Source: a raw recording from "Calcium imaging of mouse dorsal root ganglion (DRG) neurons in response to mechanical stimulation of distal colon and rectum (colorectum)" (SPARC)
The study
Mouse colorectum, spinal nerves and DRGs (T12 to S1) were removed still connected and superfused with 32–34°C Krebs solution. The colorectum was distended, sheared by flow, then perfused with chemicals while ganglia were imaged.

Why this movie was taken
It is one of many recordings made to find which DRG neurons respond to colorectal stimuli. Shown is the L6 ganglion of mouse 20200910 (saline group). By its file name, the stimulus is graded distension (steps from 15 to 60 mmHg); onset times are not recorded. VGLUT2 sensory neurons express the calcium sensor GCaMP6f (brighter when calcium rises); only a small share serve the colon. Widefield. Left: fluorescence as deposited, reduced in size. Right: the same field aligned, showing each spot's rise over baseline relative to its surroundings (black none, white 6%), lightly smoothed; it hides field-wide changes, and movement, focus shifts or debris can light it up; rings or crescents are probably dust. 175 frames, one in 7 of 1225, so brief events can be missed. No time stamps (complete recordings of this series last about 30 to 35 s); scale not recorded. Nobody chose it for what it shows; it may be uneventful.

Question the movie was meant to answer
Do any neurons in this ganglion change calcium during colorectal distension, and if so which, when and for how long?

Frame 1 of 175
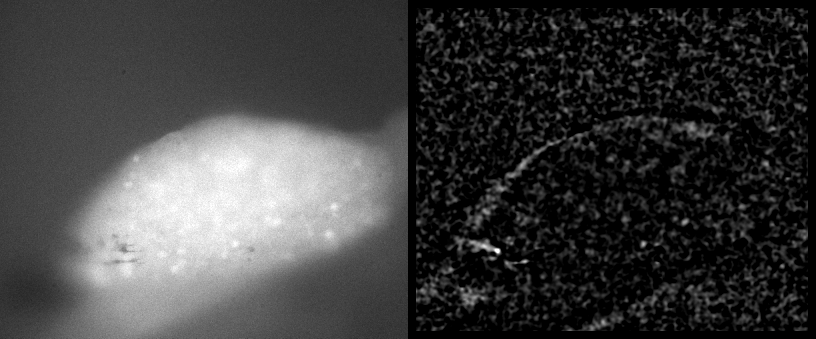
The L6 dorsal root ganglion holds the cell bodies of sensory neurons whose axons run out to pelvic organs, skin and muscle, and centrally to the spinal cord. A small minority serve the colorectum. When the gut wall stretches, mechanically gated channels in their endings depolarize the membrane, and spikes travel up the still-connected nerve. As spikes invade the soma, voltage-gated channels admit calcium, which GCaMP6f reports; in other recordings with this sensor, brief firing gives a rise within a fraction of a second and a decay over about a second, with repeated spikes summing. Graded distension should therefore recruit low-threshold afferents first and high-threshold, possibly nociceptive ones at greater pressures.

Here the ganglion appears to be at rest. VGLUT2 neurons pack it so densely that their resting sensor signal blurs into a general glow, with a few brighter somata, mostly along the lower flank. Their steady brightness could reflect high expression, shallow position or raised resting calcium, so it is not evidence of firing. No soma shows a convincing rise: the signal traces the ganglion's edge and streaks beside dark surface debris, as a slight displacement of the tissue would. Whether distension has begun cannot be told.

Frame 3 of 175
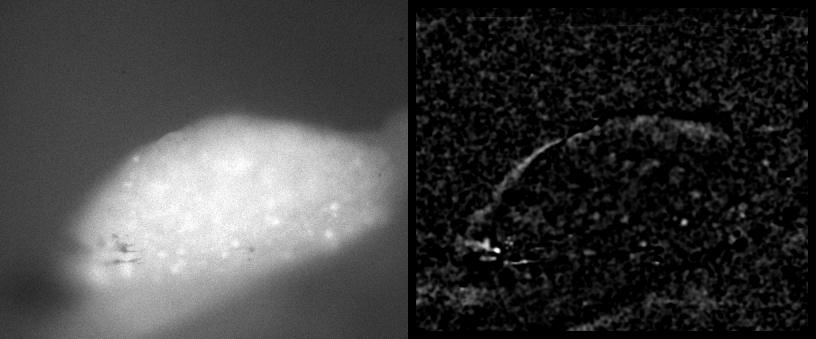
The ganglion stays essentially quiet over this interval, roughly 0.4 s if the recording lasts as long as others in its series. No neuron shows a clear calcium transient. A spike burst invading a soma should give a compact rise that fills the cell body and then decays over about a second. Instead, the strongest signal still follows the ganglion's curved margin and the surface debris, with little change in place or strength, which fits a small lasting displacement of the tissue.

One bright soma in the lower flank, toward the end of the ganglion away from the debris, carries a small spot slightly clearer than its surroundings. It was already faintly present at the start and flickers between frames, so it could be low-level firing, slight motion of a bright cell or noise. Colorectal afferents may not yet be stretched to threshold, or this ganglion may have few in focus; the frames cannot separate these.

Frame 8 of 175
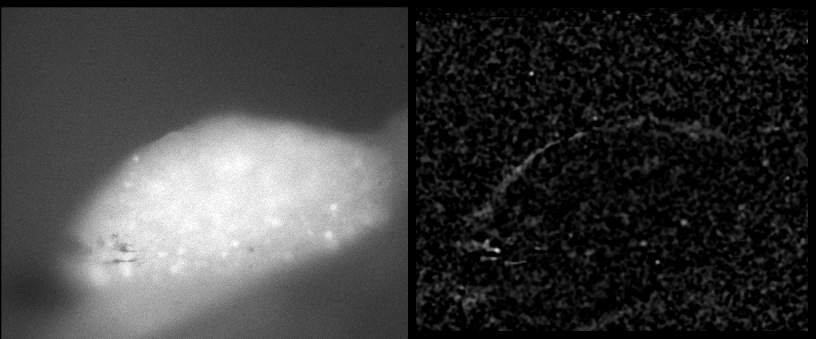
The ganglion starts to leave the position it has held from the beginning, but none of its neurons shows a convincing calcium transient. The signal along its curved margin and beside the debris holds through most of this second, then weakens across the last two frames. Over the same frames a blank strip opens along the top of the field, because the deposited recording was shifted to follow the moving tissue. Distending the colorectum probably pulls on the attached nerves: in this type of preparation, computer-controlled pressure columns deliver the steps (PMC6513768), and two other distension recordings of this ganglion start to shift at the same frame. Flow or handling would be less likely to repeat so exactly, so this may mark the first pressure step, although pressure itself is not recorded.

The lower-flank soma noted earlier stayed steady for most of the interval, then dimmed together with the margin. That shared timing favours motion of a bright cell over firing. New pinpoints appear only in the last frame, one of them outside the ganglion, so they are not evidence of recruited afferents.

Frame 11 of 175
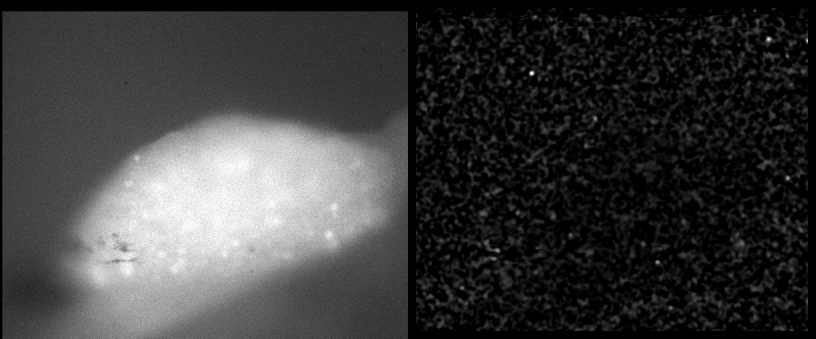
One afferent soma inside the ganglion, a short way in from the debris, begins to brighten in the last of these frames. It is a compact spot the size of a cell body, rising from noise within one or two frames, while the margin and debris signals have already levelled off. A brief spike burst loading the soma with calcium would look like this; a decay over about a second would support it.

The ganglion meanwhile completes its displacement within about half a second and stops at a new position, as the blank strip finishes widening. Weak signals appear at the debris-end soma and at somata on the far-end lower flank as it moves. They arrive with the displacement, so a change of position or depth is a likelier cause than firing.

The pinpoints persist at fixed positions, and the clearest lie outside the ganglion, where there are no somata. They are probably specks on the optics, exposed as the image was shifted to follow the tissue. One near the ganglion's lower edge behaves the same way.

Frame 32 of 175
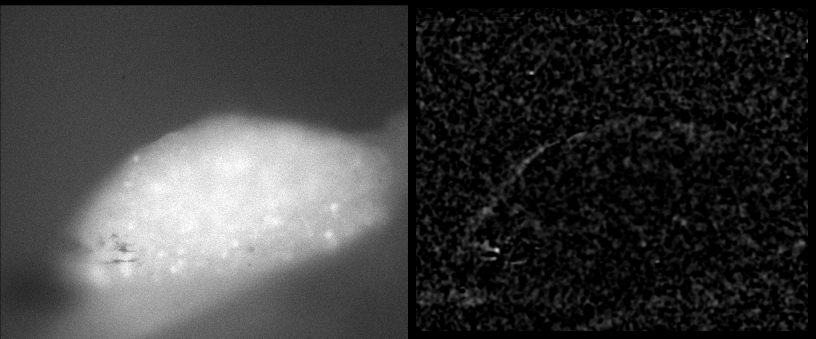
One afferent fires early in this interval. The inner soma near the debris peaks in the first frame, falls to about a third within 0.8 s and is back in the noise after about 1.5 s, while the displaced ganglion stays still. Its compact shape, fast rise and slower decay fit a brief spike burst followed by calcium clearance, and the lack of movement makes an artefact unlikely. It comes within about a second of the displacement, so stretch could have triggered it, but one event does not establish that.

The ganglion holds its displaced position for about 4 s. The debris-end soma and the far-end lower-flank somata keep weak, nearly level signals throughout, without the decay of a burst. Tonic firing of slowly adapting afferents is possible, but the signals came with the displacement, so an offset in depth is likelier.

In the last frame the strip narrows by more than half, and the curved margin and debris edges light up again as at the start. The ganglion is therefore returning toward its original position, about 4.5 s after leaving it, a duration close to the 5 s pressure steps used in this preparation (PMC6513768).

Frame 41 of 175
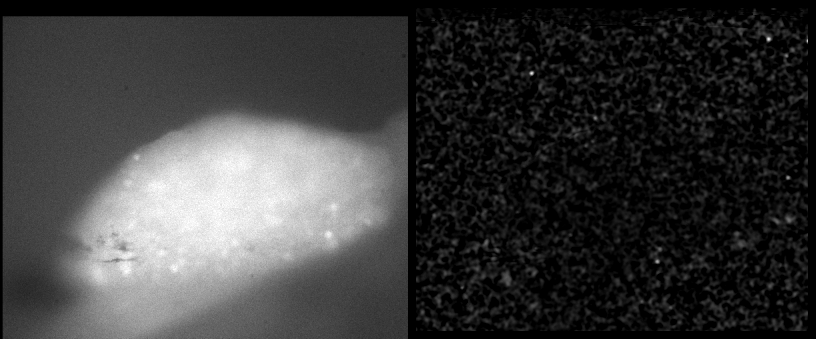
The ganglion stays near its original position for about a second and a half, then is pulled away again, with no convincing calcium transient. Its margin and the debris edges strengthen almost at once, hold, then vanish within about two frames as the blank strip opens wider than before. This displacement is about a third larger than the first and begins about 33 frames (roughly 6 s) after it. A regular, larger pull fits a second, higher pressure step transmitted through the nerves; spontaneous contraction or flow is less likely to step up this way.

The lower-flank soma noted earlier gains a small compact signal while the tissue is at its original position and loses it with the margin. A spike-driven transient should outlast the movement, so this second coincidence strengthens the motion reading. In the last frame, weak signals reappear at the debris-end soma and on the far-end lower flank, again as the tissue shifts. The inner soma that fired earlier stays quiet.

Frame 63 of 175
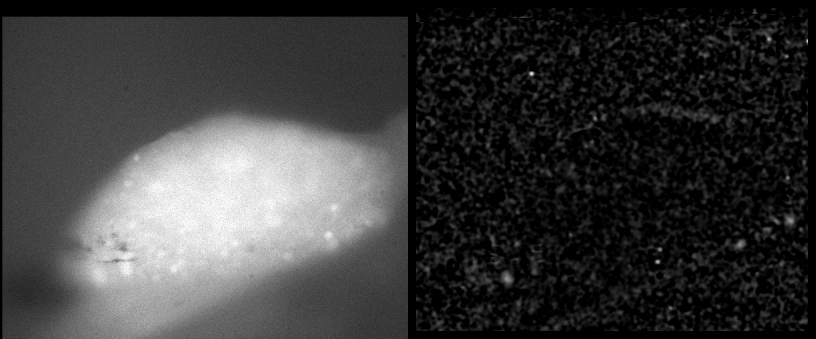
The inner soma near the debris fires again, about 2 s after the ganglion was displaced. It goes from noise to a small compact peak within two or three frames and fades over about a second, while the margin and the tissue's position hold steady. This is its second such transient, so it is a neuron that fires intermittently. It comes later after the displacement than the first did, so it is not tightly timed to the pull.

The debris-end soma and two or more somata on the far-end lower flank carry stronger signals than in the first displacement. They reach their level within a frame or two of the shift and then stay almost flat for about 4 s. Sustained firing of slowly adapting stretch afferents could hold calcium up this way, and a larger signal at a larger step would fit intensity coding. However, the upper margin forms a faint band over the same period and other flank somata dim, so a change in depth that brings the lower flank into better focus is more likely. A rise or decay independent of the margin would strengthen the case for firing.

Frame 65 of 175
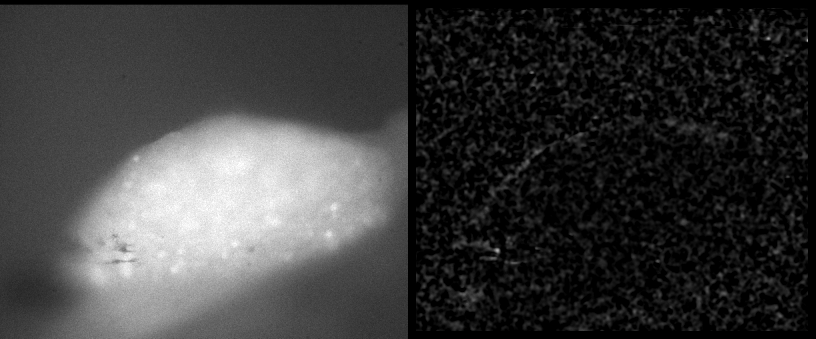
The ganglion snaps back toward its original position after about 4.5 s away, and its flank somata lose their signals within about 0.4 s. The blank strip narrows in one frame, the curved margin and debris edges light up and the fixed specks fade, as at the end of the first displacement. The equal duration supports timed pressure steps.

The flank signals appear to dip just before the jump, but the smoothing in time blurs so sharp a change, and the unsmoothed fluorescence of the far-end somata falls only with the jump. Simultaneous loss in several separate cells, with little sign of a slower calcium tail, fits the tissue moving back through focus better than afferents falling silent together. A shared end to stretch-evoked firing when the pressure is released remains possible, but GCaMP6f signals would usually decay more gradually. No distension response is established in these cells.

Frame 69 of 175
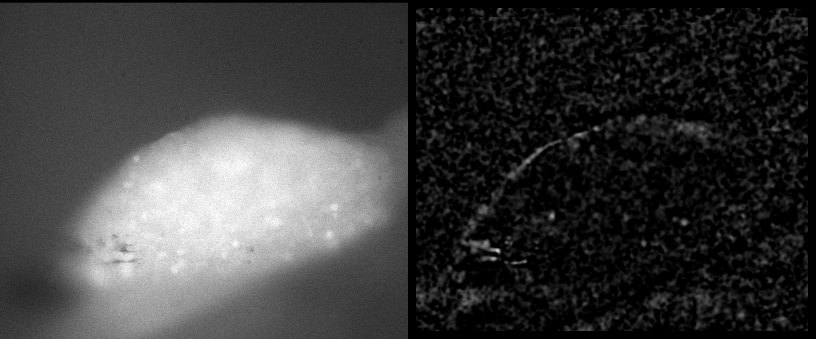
The inner soma near the debris fires a third time, now while the ganglion rests near its original position. It is absent as the tissue settles, appears as a compact spot within one or two frames and is brightest at the end. The margin and debris signals have largely plateaued by then, so this rise is not tied to the jump. Spikes loading calcium into a single cell body would act this quickly. Since the two earlier transients came during displacements, a third between them means that the cell does not need the pull, and presumably not the distension, to fire. After-discharge as pressure falls, spontaneous firing or input from another organ could each explain it.

The lower-flank soma noted earlier brightens as the margin does and then stays steady. It does so whenever the tissue is at this position, which makes motion or focus its likeliest cause.

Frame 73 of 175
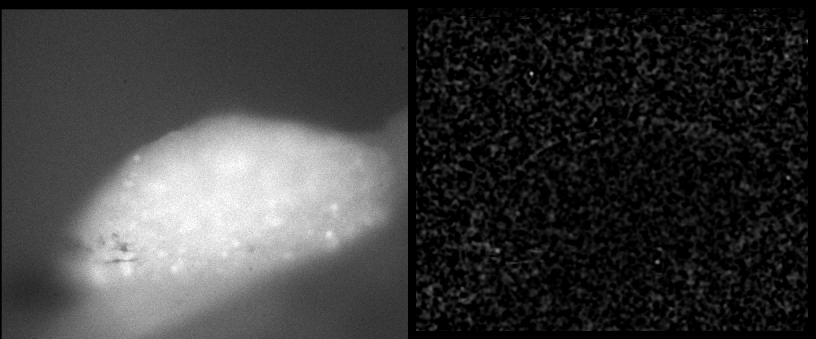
The inner soma near the debris loses about half its signal over this interval, just under a second. Most of that fade happens while the margin and debris edges still hold, so it reflects calcium clearing from the cell after a brief burst rather than movement. The fade is unfinished in the last frame. The lower-flank soma noted earlier barely dims until the tissue starts to move, so the two cells do not share a cause.

In the last frame the ganglion leaves its original position again: the margin collapses, the fixed specks reappear and the blank strip starts to widen. This third departure comes about 33 frames (roughly 6 s) after the second. Regular departures, each held for about 4.5 s, fit the timed pressure steps used in this preparation, where the colorectum is distended at 15, 30, 45 and 60 mmHg for 5 s each (PMC6513768). Rhythmic gut contraction is less likely to keep such even timing.

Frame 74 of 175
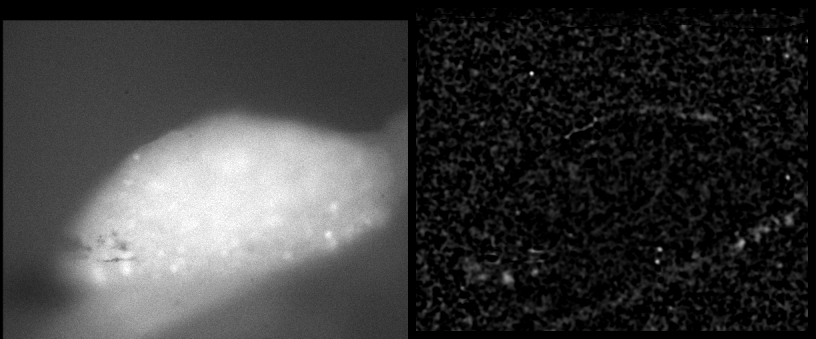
The ganglion completes its third displacement within this interval of about 0.2 s, and it is pulled further than in the first two. Three successively larger pulls fit rising pressure steps acting through the attached nerves.

The debris-end soma and the far-end lower-flank somata light up together, along with parts of the upper margin and streaks beside the debris. They did the same, more weakly, in the earlier displacements, so their brightness follows how far the tissue has moved. Synchronous recruitment of slowly adapting afferents by a higher pressure step could also be this fast and this graded. However, firing would not brighten debris edges, and somata in the middle of the ganglion soften as the lower flank becomes clearer, as expected if the ganglion tilts or rises through focus. The inner soma is still dimming from its last transient.

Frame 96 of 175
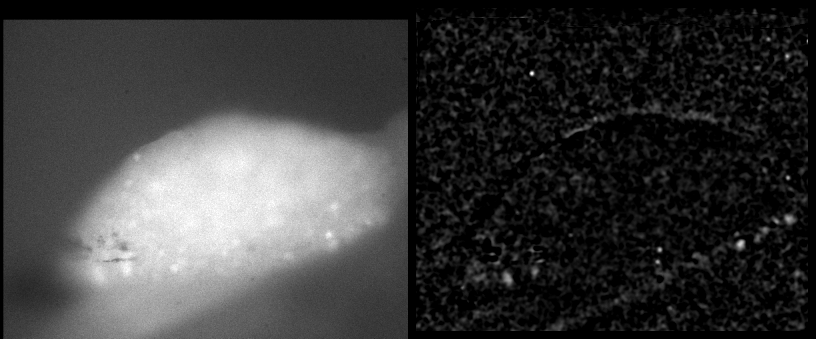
The inner soma near the debris fires again while the ganglion is held in its displaced position. About 2 s into this interval it brightens within two or three frames, then fades over about a second, with no change in the tissue's position. The spot is broader and fainter than when the tissue was at its original position, as a cell slightly out of focus would be. This is its fourth transient, and its delay after the displacement, about 3 s, differs again from the earlier ones, so it is not locked to the pull.

The debris-end soma and the far-end lower-flank somata keep their signals almost level for about 4 s. Slowly adapting stretch afferents could hold somatic calcium up like this by firing tonically during a pressure step, so the plateau alone does not exclude a response. However, the upper margin and debris edges stay lit too, so a lasting offset in position or depth remains likelier.

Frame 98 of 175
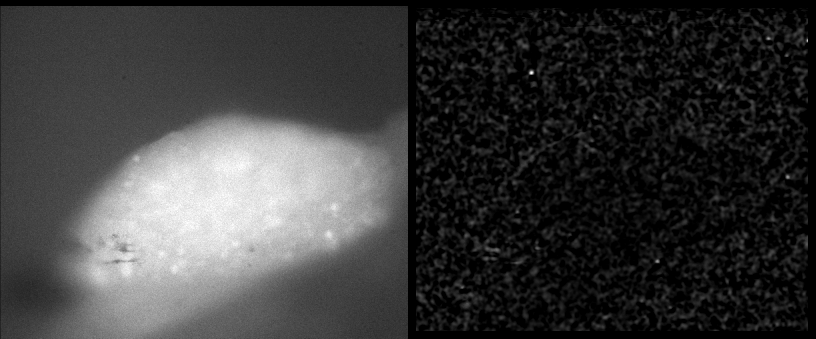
The ganglion returns toward its original position, and its flank somata lose their plateau together within about 0.4 s. The debris-end and far-end lower-flank signals weaken with the upper margin as the strip starts to narrow, then sink into noise when it narrows sharply, leaving only faint streaks at the debris and a thin trace of margin. The displacement has again lasted about 4.5 s, as the first two did, which keeps timed pressure steps the best explanation for the movement.

Neurons at opposite ends dimming with a non-neuronal edge, at the end of every displacement so far, is hard to explain by firing. Tonically active stretch afferents falling silent as pressure drops would probably leave calcium decaying more gradually, and would not take the margin with them. The long plateau was therefore most likely an offset in depth or position. No distension response is evident in these cells.

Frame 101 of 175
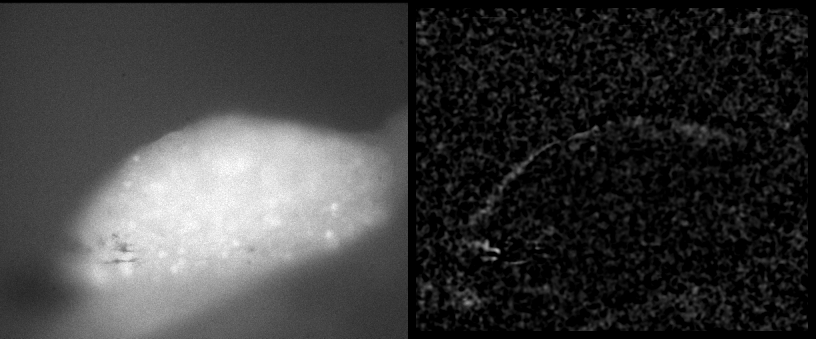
The ganglion settles at its original position over about half a second, and no neuron shows a convincing calcium transient as it does. The curved margin and the debris edges return within a frame or two, then gain only slightly, while the fixed specks fade: the same pattern as after the earlier displacements. A diffuse patch also appears just beyond the debris end, near the attached nerve, where the tissue's edge has probably shifted.

The lower-flank soma noted earlier gains at most a faint haze, weaker than after the earlier returns, and two tiny spots in the flank interior fade to noise within two frames. The tissue may not yet have reached the same depth.

The inner soma, which fired during the previous pause, stays silent. Return to this position therefore does not by itself light the cell, which supports firing rather than movement as the cause of its transients.

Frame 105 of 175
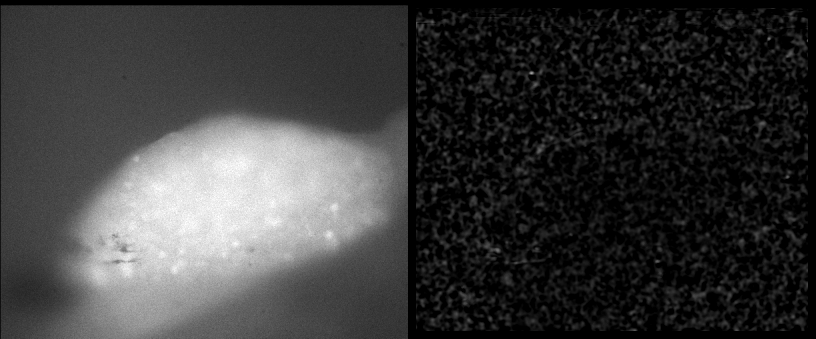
The ganglion stays at its original position for about 0.6 s, then starts to leave it again in the last frame. The margin and debris edges nearly vanish together, while the fixed specks begin to reappear. This is the fourth departure, about 32 frames (roughly 6 s) after the third. Timing this regular fits computer-timed pressure steps; pulsed superfusion is possible, but would not explain why each pull so far has been larger than the last.

The lower-flank soma noted earlier gains a small compact signal midway through, although the margin barely changes, and loses it as the tissue moves. A brief spike burst could do this, but the cell only reaches the brightness it had at this position before, so slow settling of the tissue is the likelier cause.

The inner soma near the debris stays silent throughout this pause, unlike in the previous one. Its firing is therefore irregular rather than tied to the movement cycle.

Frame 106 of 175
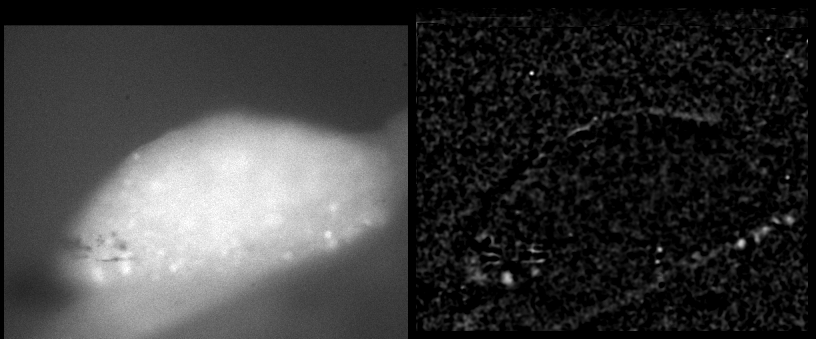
The ganglion is pulled to its furthest position yet within one frame interval (about 0.2 s), and its debris-end and far-end lower-flank somata light up together. The blank strip widens sharply as the upper margin and debris edges reappear. The same sequence accompanied the earlier departures, and both the pull and the somatic signals are larger this time, as a fourth and highest pressure step would produce.

The debris-end soma is among the brightest, with a weaker neighbour beside it, while the far-end signals form a chain along the lower border. Inner flank somata fade or soften at the same moment, which fits a change in depth or tilt bringing different cells into focus. Stretch afferents could also fire more with each step, so neither repetition nor grading excludes a response. However, firing would not brighten debris, and somata at both ends would have to be recruited together. Motion remains the likelier cause, and no distension response is established.

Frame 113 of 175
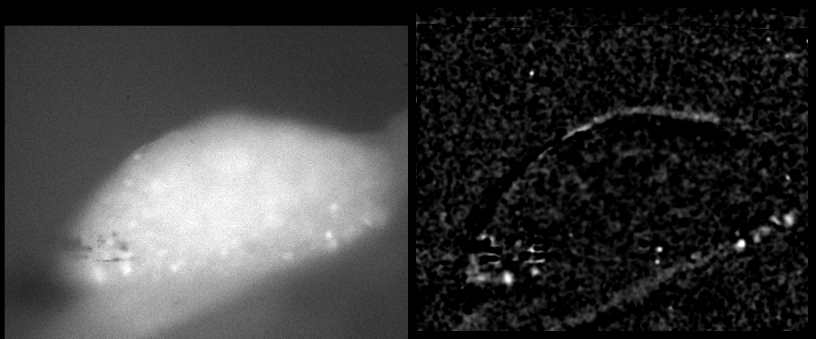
The ganglion holds its largest displacement, and its flank somata stay lit without decaying. The debris-end and far-end lower-flank signals gain in the first frame, along with the upper margin and debris edges, then hold nearly level for a little over a second. A single spike burst at the jump should have faded noticeably by now, so only continued firing could explain the plateau neuronally.

The tissue's edges argue against that. The upper margin stays bright beside a dark band, as a displaced edge would, and the lower border gains a continuous faint band running well beyond the bright somata. Both fit a lasting change in position or depth. The paired tiny spots in the flank interior hold their place and strength; they faded when the tissue was at its original position, so they are probably fixed specks.

The inner soma near the debris shows a faint, broad rise that begins about half a second in and fades slowly. It could be another small burst in a cell out of focus, but it barely exceeds the noise.

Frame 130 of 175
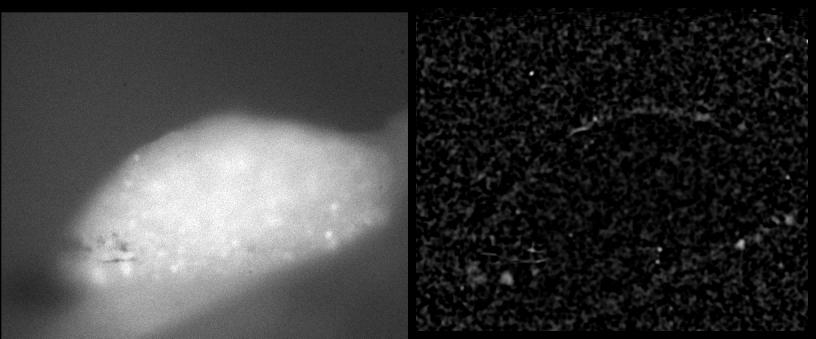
One afferent, the inner soma near the debris, fires while the ganglion is held still. About a second into this interval it rises from noise to a broad spot within three or four frames, then fades over about a second. The position of the tissue and its margin do not change, so this is a real transient in a cell blurred by the displacement. It comes about 3 s after the pull began, again without a fixed delay.

The debris-end soma and the far-end lower-flank chain stay as bright as at the start, as do the upper margin and lower border. Counting from the jump, this plateau has lasted over 4 s without decay, so one spike burst cannot explain it; tonic firing of slowly adapting stretch afferents could, but would not hold the edges up too.

In the last frame or two the ganglion starts to return toward its original position, and somata, margin and debris edges drop together. What remains in the flank somata matches a tissue only halfway back, so it need not be calcium still clearing. No distension response is evident in them.

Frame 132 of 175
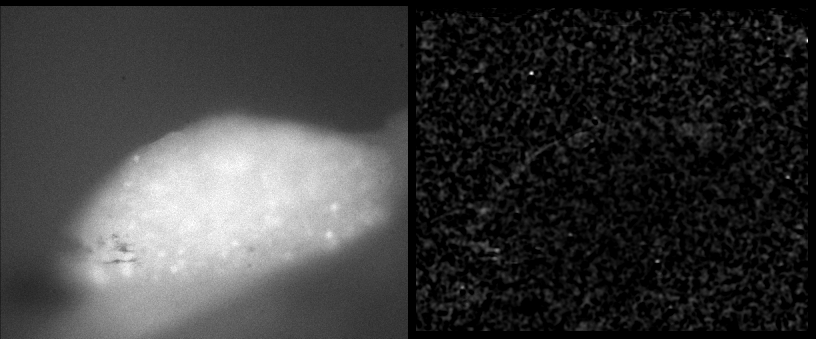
The ganglion continues back toward its original position, and the remaining signal in its flank somata nearly disappears within about 0.4 s. The far-end lower-flank cells sink into noise first, while the debris-end soma leaves a faint trace a little longer. Clearing calcium could give such a short tail, but the blank strip is also narrowing more slowly than after the earlier displacements, and the central upper margin and the displaced debris streaks vanish over the same frames. The slower mechanical recovery after the largest pull explains the tail well enough.

As those edges disappear, the stretch of margin nearer the debris end and other debris edges faintly light up, the pattern seen whenever the tissue is near its original position. That the somata are lost at this crossing fits a position or depth effect better than stretch afferents falling silent together. The inner soma shows at most a faint flicker. No distension response is evident.

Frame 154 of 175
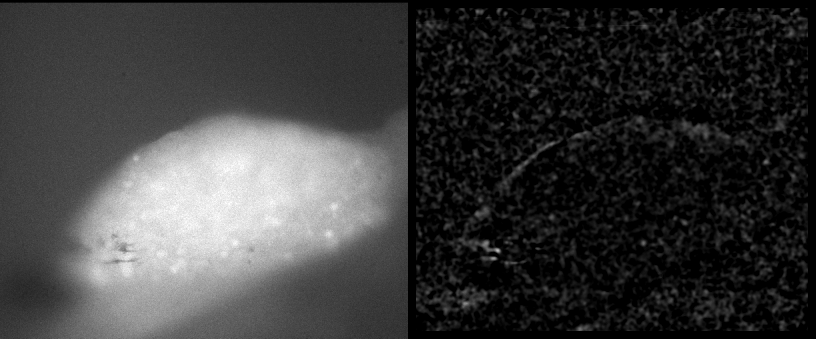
The inner soma near the debris produces the strongest calcium transient so far. It rises from frame 136 in two steps, a first peak about 1 s into the interval and a higher one about 0.8 s later, then decays over roughly 2 s to about a quarter of its peak. The stepped rise probably reflects two bursts of spikes whose calcium sums, with the decay reflecting clearance once firing slows. The ganglion stays near its original position and the margin and debris signals stay nearly level, so neither a jump nor refocusing explains it. It is about twice the size of the transient this cell produced at nearly the same position between the second and third displacements, so the difference is unlikely to be focus alone.

No other neuron clearly joins it, and the flank somata stay dark. The firing starts about 1 s after the largest pull ended. After-discharge following strong distension, or a response to unloading, could cause it, but this cell has fired irregularly throughout, so spontaneous bursting is as likely.

